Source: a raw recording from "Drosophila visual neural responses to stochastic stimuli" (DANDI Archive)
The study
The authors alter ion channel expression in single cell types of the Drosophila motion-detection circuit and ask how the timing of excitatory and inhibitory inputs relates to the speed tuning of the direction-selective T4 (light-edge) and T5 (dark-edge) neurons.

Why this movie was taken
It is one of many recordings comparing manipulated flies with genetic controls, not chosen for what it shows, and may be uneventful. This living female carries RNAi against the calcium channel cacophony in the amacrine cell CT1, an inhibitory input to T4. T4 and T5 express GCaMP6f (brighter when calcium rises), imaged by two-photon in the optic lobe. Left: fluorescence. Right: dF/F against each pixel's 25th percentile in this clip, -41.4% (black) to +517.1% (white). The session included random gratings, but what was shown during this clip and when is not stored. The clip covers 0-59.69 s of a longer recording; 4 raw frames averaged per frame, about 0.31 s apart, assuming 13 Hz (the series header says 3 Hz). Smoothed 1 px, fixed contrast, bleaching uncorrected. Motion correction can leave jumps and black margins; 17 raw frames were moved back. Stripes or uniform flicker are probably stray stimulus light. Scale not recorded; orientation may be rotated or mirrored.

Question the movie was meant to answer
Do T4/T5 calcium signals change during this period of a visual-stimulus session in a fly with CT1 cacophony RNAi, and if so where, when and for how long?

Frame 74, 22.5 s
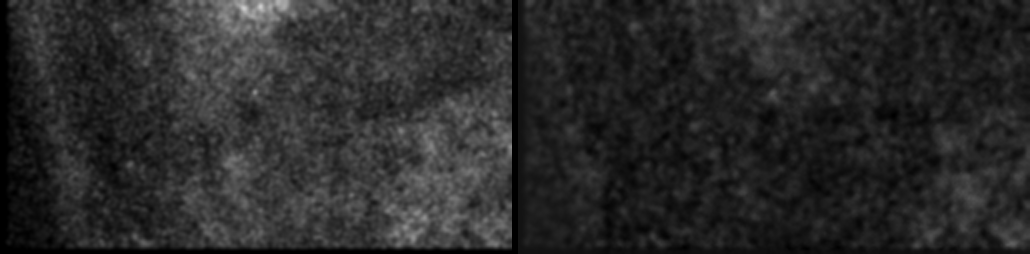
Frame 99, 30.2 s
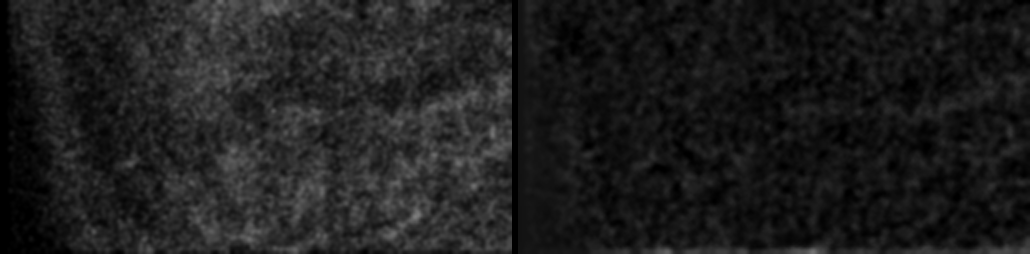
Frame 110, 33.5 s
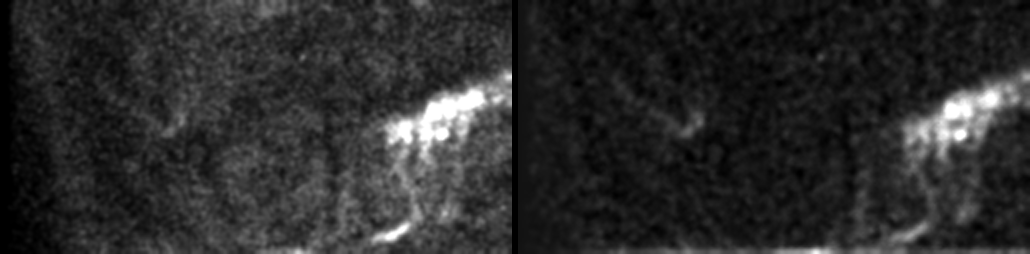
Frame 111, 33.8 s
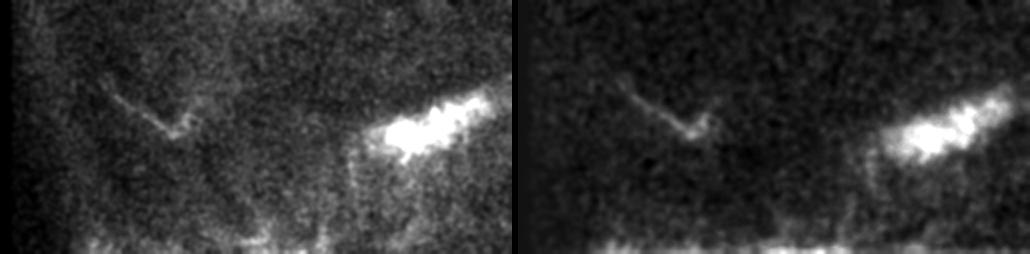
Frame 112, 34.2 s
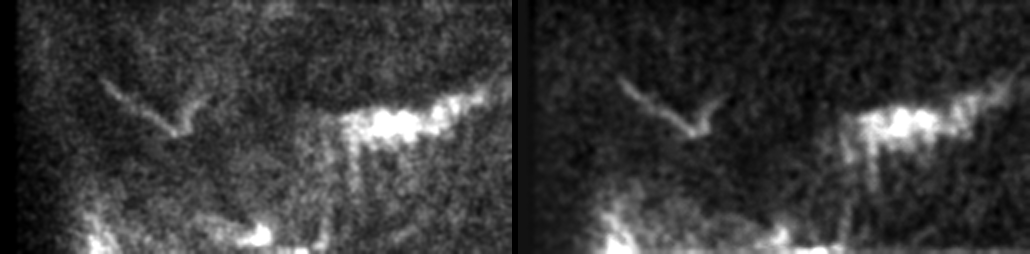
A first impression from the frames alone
During the dark-edge wave, the layer preferring the opposite direction seems to light together with the preferred strip. Seen: at 25.5 s the close-up shows two streams. The lower stream follows the strip expected for this direction. Separate bright foci lie higher, about where the opposite-direction layer has its beads at 33.5 s. In the light-edge wave of the same direction (13.5 s) the strip is far brighter, but that upper place stays almost dark. The reverse dark wave at 45.8 s also has foci low in the field, near the start of the strip, though fibres pass there too. The summary assigns one direction to each layer and does not mention this overlap. Known: CT1 is inhibitory and supplies a larger share of T5 input than of T4 input. Inference: T5 may respond in its null direction more than T4 does here, which is what weakened CT1 inhibition could cause. Thin fibres crossing the upper layer, or a small depth change, remain possible. One fly cannot link the overlap to the knockdown.

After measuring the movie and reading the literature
Dark edge briefly lights opposite-direction layer locally
As one dark edge swept by in one fly, two spots in the brain layer that normally answers the opposite direction also lit up; one recording cannot say why, and a weaker version in a fly whose CT1 cell was untouched argues against tying it to the CT1 knockdown.

T4 and T5 terminals fill stacked lobula plate layers, each preferring one direction. In this fly a lower strip carries outward waves (13.5 s light, 25.5 s dark) and an upper band carries inward waves (33 and 45 s). The first reader saw the upper band light during the dark outward sweep and suggested weakened CT1 inhibition.

What cannot be tested comes first. There is one sweep per polarity in one fly, no stimulus log, and neither other CT1-knockdown movie could be scored. The cause is therefore untested.

The signal itself is present. Two of two upper foci in frame 84 lie inside the upper band and outside the lower strip. A separate upper peak exceeds everything in quiet periods in 4 of 10 columns, strongly in three (51-65 against a quiet maximum of 20). It lasts about three frames, and the same spots respond more strongly to their own direction.

It is narrower than described. Nothing appears at the far right. The light sweep passes the same test marginally in 3 of 10 columns (20.7-22.1), and the averaged opposite-layer share is 0.28 for dark and 0.19 for light. The contrast is large only at one place. The low foci at 45 s lie where fibres climb to the upper band.

In other flies there is no strict repeat. A Mi1 slowpoke fly with CT1 untouched has a larger averaged share (0.41 dark, 0.17 light), but 0 of 10 columns beat its quiet maximum and 2 of 10 beat the 99th percentile. A slo control has 0 of 7 columns and a share of 0.04. These counts neither support nor exclude a genotype effect.

Could processing have made it? Each frame averages four raw frames, so events within 0.3 s merge, and a displaced raw frame could copy the strip upward. The upper patch does resemble the strip 33 px below (0.65) and shares its time course, but unrelated frames reach 0.56-0.63 and no margin darkening appears. This is unlikely, not excluded. Fibres in the band also remain possible.

The best account, inferred at about 55%, is a weak local null-direction response of some T5 cells within ordinary variation. Normal edge selectivity near 0.8 already implies a null response of about a tenth (PMC5582866), and raised null responses in T5 are known after blocking C2 and C3 (PMC13211874), the nearest paper opened. The source paper could not be opened. Overall: a real but local event, an unsupported cause, and little left as new.

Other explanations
1. Fibres or neurites in the upper layer, about 15%. For: fibres climb to the upper band (f110, f152) and a thin line runs along its top at f82; foci centre 5-9 px above the band centre; weak pattern match. Against: foci lie in the terminal band.
2. Focus change, or displacement inside the 4-frame average that copies the lower stream upward, about 10%. For: the f84 upper patch correlates 0.65 with the lower stream 33 px below and the two rise and fall together. Against: unrelated frames reach 0.56-0.63 with a free shift, and the lower margin does not darken at f84 (1.27 of quiet, against 1.29 at f78); the foci span f83-85 with small measured shifts. Not excluded without raw frames.
3. Null response released by CT1 cacophony RNAi, about 10%. For: one knockdown fly positive, one unmanipulated control negative; CT1 is on the null side of T4/T5 (PMC7069908). Against: suggestive version with CT1 intact; 0 of 2 other knockdown movies scorable.
4. Any altered upstream timing (CT1 RNAi or Mi1 slo), about 5%. Against: n=2 manipulated flies, one failing the strict test; Mi1 feeds T4, not T5.

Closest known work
- PMC13211874 (opened), nearest: blocking GABAergic C2 and C3 together enhances null-direction calcium responses in T4 and T5, from all lobula plate layers; C2 alone raises T5 responses near the null direction. Same: null response in T5 as inhibition is altered. Differs: C2/C3 and not CT1; 6-8 flies per group, not one sweep. It cites CT1 as suggested null-direction suppression.
- PMC5582866 (opened): edge direction selectivity about 0.8 for T4 and T5, implying null about 0.11 of preferred; T5 null-direction suppression differed from T4 in one of six conditions. Same: normal null response. Differs: no CT1 manipulation.
- PMC7069908 (opened): review placing CT1 on the null side of T4/T5 dendrites. No such observation in the passages read.
- PMC8371135 (opened): CT1, Tm9 and Tm2 carry ON information to T5. No null-layer signal in the passages read.
What is left as new: a single local example in a CT1-RNAi fly, with no demonstrated cause.

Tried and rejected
- Layer masks drawn from the light waves: biased toward light selectivity and let the strip's flank into the upper band; replaced by depth profiles and the separate-peak test.
- An earlier claim that other6 clearly repeats the effect: withdrawn after a check (0 of 10 columns).
- An earlier '20 SD' figure: dropped, because it chose the best column and frame.
- Ghost-copy test: not distinctive; rival kept at low weight.
- Low foci at 45 s as a reciprocal null response: not used, fibres run there. Lower-layer signal in inward waves is about 0.4-0.9 dF/F for both polarities.
- other2: almost no dark outward response. other3 and other5: layers do not separate comparably.
- f113-114 failed registration (r 0.35 and 0.10) and were left out.

